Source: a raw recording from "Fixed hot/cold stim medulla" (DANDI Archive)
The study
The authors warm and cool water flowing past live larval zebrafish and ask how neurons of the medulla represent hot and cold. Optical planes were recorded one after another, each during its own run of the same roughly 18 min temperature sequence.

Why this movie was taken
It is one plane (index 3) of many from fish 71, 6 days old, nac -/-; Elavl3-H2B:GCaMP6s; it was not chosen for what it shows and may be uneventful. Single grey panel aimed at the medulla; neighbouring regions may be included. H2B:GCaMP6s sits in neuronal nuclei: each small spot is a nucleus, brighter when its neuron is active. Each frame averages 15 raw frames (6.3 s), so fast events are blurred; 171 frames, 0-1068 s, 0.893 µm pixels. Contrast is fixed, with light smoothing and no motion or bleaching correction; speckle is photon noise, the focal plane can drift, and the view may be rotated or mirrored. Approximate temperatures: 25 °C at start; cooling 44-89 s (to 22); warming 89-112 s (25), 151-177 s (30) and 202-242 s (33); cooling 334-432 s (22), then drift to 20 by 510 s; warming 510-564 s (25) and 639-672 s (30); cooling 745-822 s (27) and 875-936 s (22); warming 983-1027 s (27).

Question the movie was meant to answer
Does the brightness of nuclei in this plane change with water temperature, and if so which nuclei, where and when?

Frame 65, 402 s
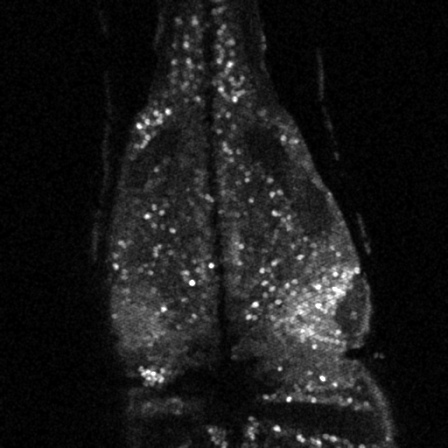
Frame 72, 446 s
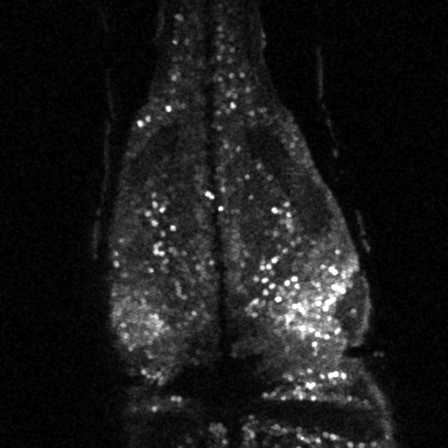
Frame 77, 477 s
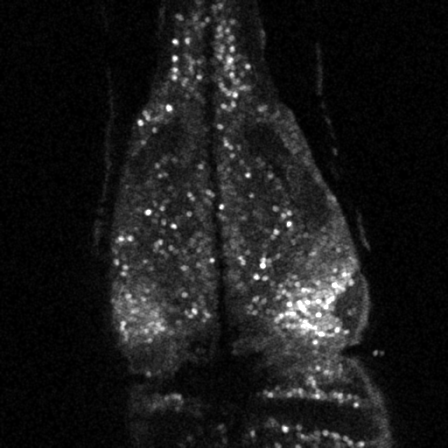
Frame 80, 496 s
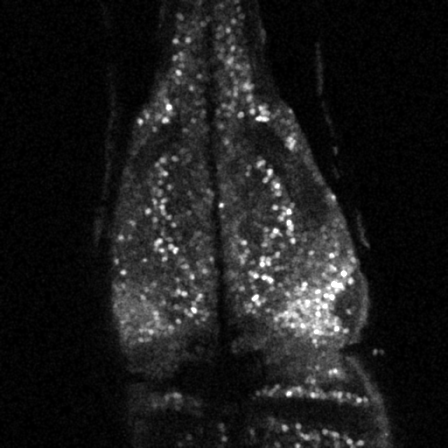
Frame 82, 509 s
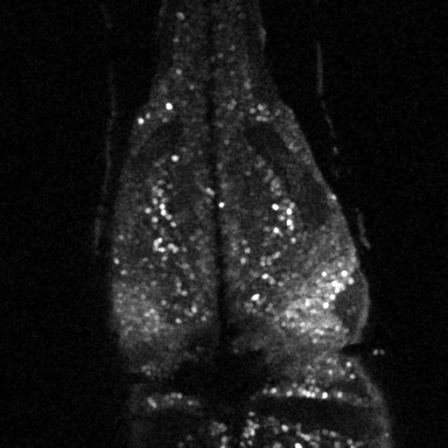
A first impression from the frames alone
Reproducible, sustained cold recruitment of the probable granule-cell fields. Seen: many individual nuclei emerge in the dense fields in each cold period (57-94 s, about 383-515 s, 892-987 s). They persist during slow drift and give way to a diffuse glow in warm water. Established: cerebellar granule cells carry sensory and motor context. Inference: a large population carries a sustained cold-related signal rather than only a cooling transient. Whether this is thermal sensation, altered motor state or arousal is open, as is the anatomical identity.

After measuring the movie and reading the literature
Cold water repeatedly activates dense front-hindbrain nuclei
In two dense, probably cerebellar patches of a young zebrafish's hindbrain, about four in ten of the counted nuclei brightened in both long cold periods and almost none in both warm periods, while cold-excited spots also appeared across the rest of the brain.

Untested first: there is no tail record, cell marker, atlas or constant-temperature control here, so cause and cell type cannot be settled.

What is seen is robust in this fish. Among nuclei chosen only from 25 °C frames, 36 of 85 in the main movie's two fields are active in both long cold bouts, against 4 of 85 in both warm periods. Over nine fields in three fish it is 137 of 343 against 9 of 343; some fish 71 nuclei may be counted in two planes. Largely the same nuclei return, least clearly on the left (bout correlations 0.25-0.77; right 0.61-0.82). My first selection favoured cold-active cells and overstated the size of the response. Field traces match the timing of cold far better than any circular shift.

It repeats in planes 1 and 5 of this fish and in fish 73, but weakly in fish 72 (5 of 33) and not in the left field of plane 1. Only fish 71 is clean of temperature-linked image shifts. In fish 73 the right field's link with cold nearly vanishes once shift and other hindbrain activity are removed (0.05), which speaks against an independent field signal there.

'Sustained' is broadly fair: activity lasts through the holds, falling by half-time in 7 of 9 fields in the long bout but only 3 of 9 in the later one. A cold threshold fits better than cooling rate in 8 of 9 fields, although cooling above 26.5 °C already lifts the right field and the opening 25 °C period is raised. The rapid loss on rewarming can be explained by a sensor delay of about 20 s, so I withdraw it. The 'diffuse glow' is ordinary baseline.

Could the processing have made it? Averaging to 6.3 s, fixed contrast and smoothing cannot create brightening tied to three cold periods in the same nuclei. Averaging does hide swim-linked events, and no correction of motion or depth was made. In fish 71 the cold images do not resemble neighbouring planes. A cold effect on the dye may add to size, but change is far from uniform.

The fields are not special: 17-48% of brain pixels rise more than 30% in cold in all six movies. A cold-driven change in movement or arousal is nearly as likely as thermal sensation. Granule identity is inferred from position and packing.

No source paper was found. The nearest opened paper, PMC10310322, already reports cold-excited hindbrain and midbrain neurons; PMC11255392 reports sustained granule-cell responses to light. What remains is a new place and stimulus for a known kind of response.

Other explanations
1. Cold-altered motor or arousal state: about 45% as main driver. Cannot be tested without tail data. Fields correlate with caudal midline activity (r 0.50-0.77) and medullary activity (0.34-0.75) in fish 71; partial r with cold after removing both and frame motion 0.46-0.86. In fish 73 right, the partial r falls to 0.05 after removing image shift and rest-of-hindbrain activity; fish 73 left 0.36, fish 72 0.41; fish 71 0.77-0.92 in 5 of 6 fields, 0.14 in plane 1 left. The proxy may itself be cold-driven. Not excluded.
2. Focus shift: about 5% in fish 71, 15-20% as a contributor in fish 72 and 73. Main right cold image matches its own mid image (0.81), not planes 1 or 5 (0.10, 0.27); left 0.59 against -0.01 and 0.25; difference images do not point to neighbours. But image shift follows temperature in fish 72 and 73 (|r| 0.64-0.95; about 0 in fish 71 main). Given shift alone, partial r is 0.38 and 0.61 (fish 73) and 0.68 (fish 72). Small depth changes not excluded.
3. Temperature effect on GCaMP: about 5% as sole cause, may add to size. Predicts a uniform graded change; the median brain pixel changes 0.05-0.28 and some fall.
4. Cooling transient only: poor fit and activity persists through holds.
5. Bleaching or saturation: response returns three times; 0.05% of pixels saturated.

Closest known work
Nearest: PMC10310322 (opened, passages only; MINE, 2023). Same: nuclear GCaMP6s larvae under two-photon, and a cluster excited by colder temperature, mostly in hindbrain and midbrain; tail tracked, scan stabilised. Differs: random laser heating; my search for 'cerebell' in it returned no cerebellar passage. What is left as new: the location in the dense anterior fields, cold water flow down to 20 °C, and repeatability over bouts.
PMC11255392 (opened, passages): granule cells give sustained, graded, history-dependent responses to luminance. Same kind of signal in a marked granule population; differs in sense.
PMC5025543 (opened, passages): cold as a larval stressor, behaviour only; fits the arousal rival.
PMC5701187 (abstract only): granule population activity in optokinetic behaviour.
Haesemeyer 2018 and 2019: not opened, known only through PMC10310322.

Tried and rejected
Early shut-off on rewarming: at equal recorded temperature (21-24 °C) main right is 1.03 cooling against 0.21 warming, but 0.83 against 0.85 if the water leads the sensor by 20 s; by 20-30 s the asymmetry is gone or reversed in all 9 fields. Withdrawn.
Consistent adaptation: 7 of 9 fields in the long bout but 3 of 9 in the later one. Dropped as a headline.
97th-percentile nuclei and shared baselines: biased; replaced by 25 °C selection and separate baselines.
Spatial contrast (SD/mean): weak in the main movie (r -0.25, 0.01 with temperature), because warm frames also hold bright cells.
Field specificity: rejected. Left field of plane 1: negative.

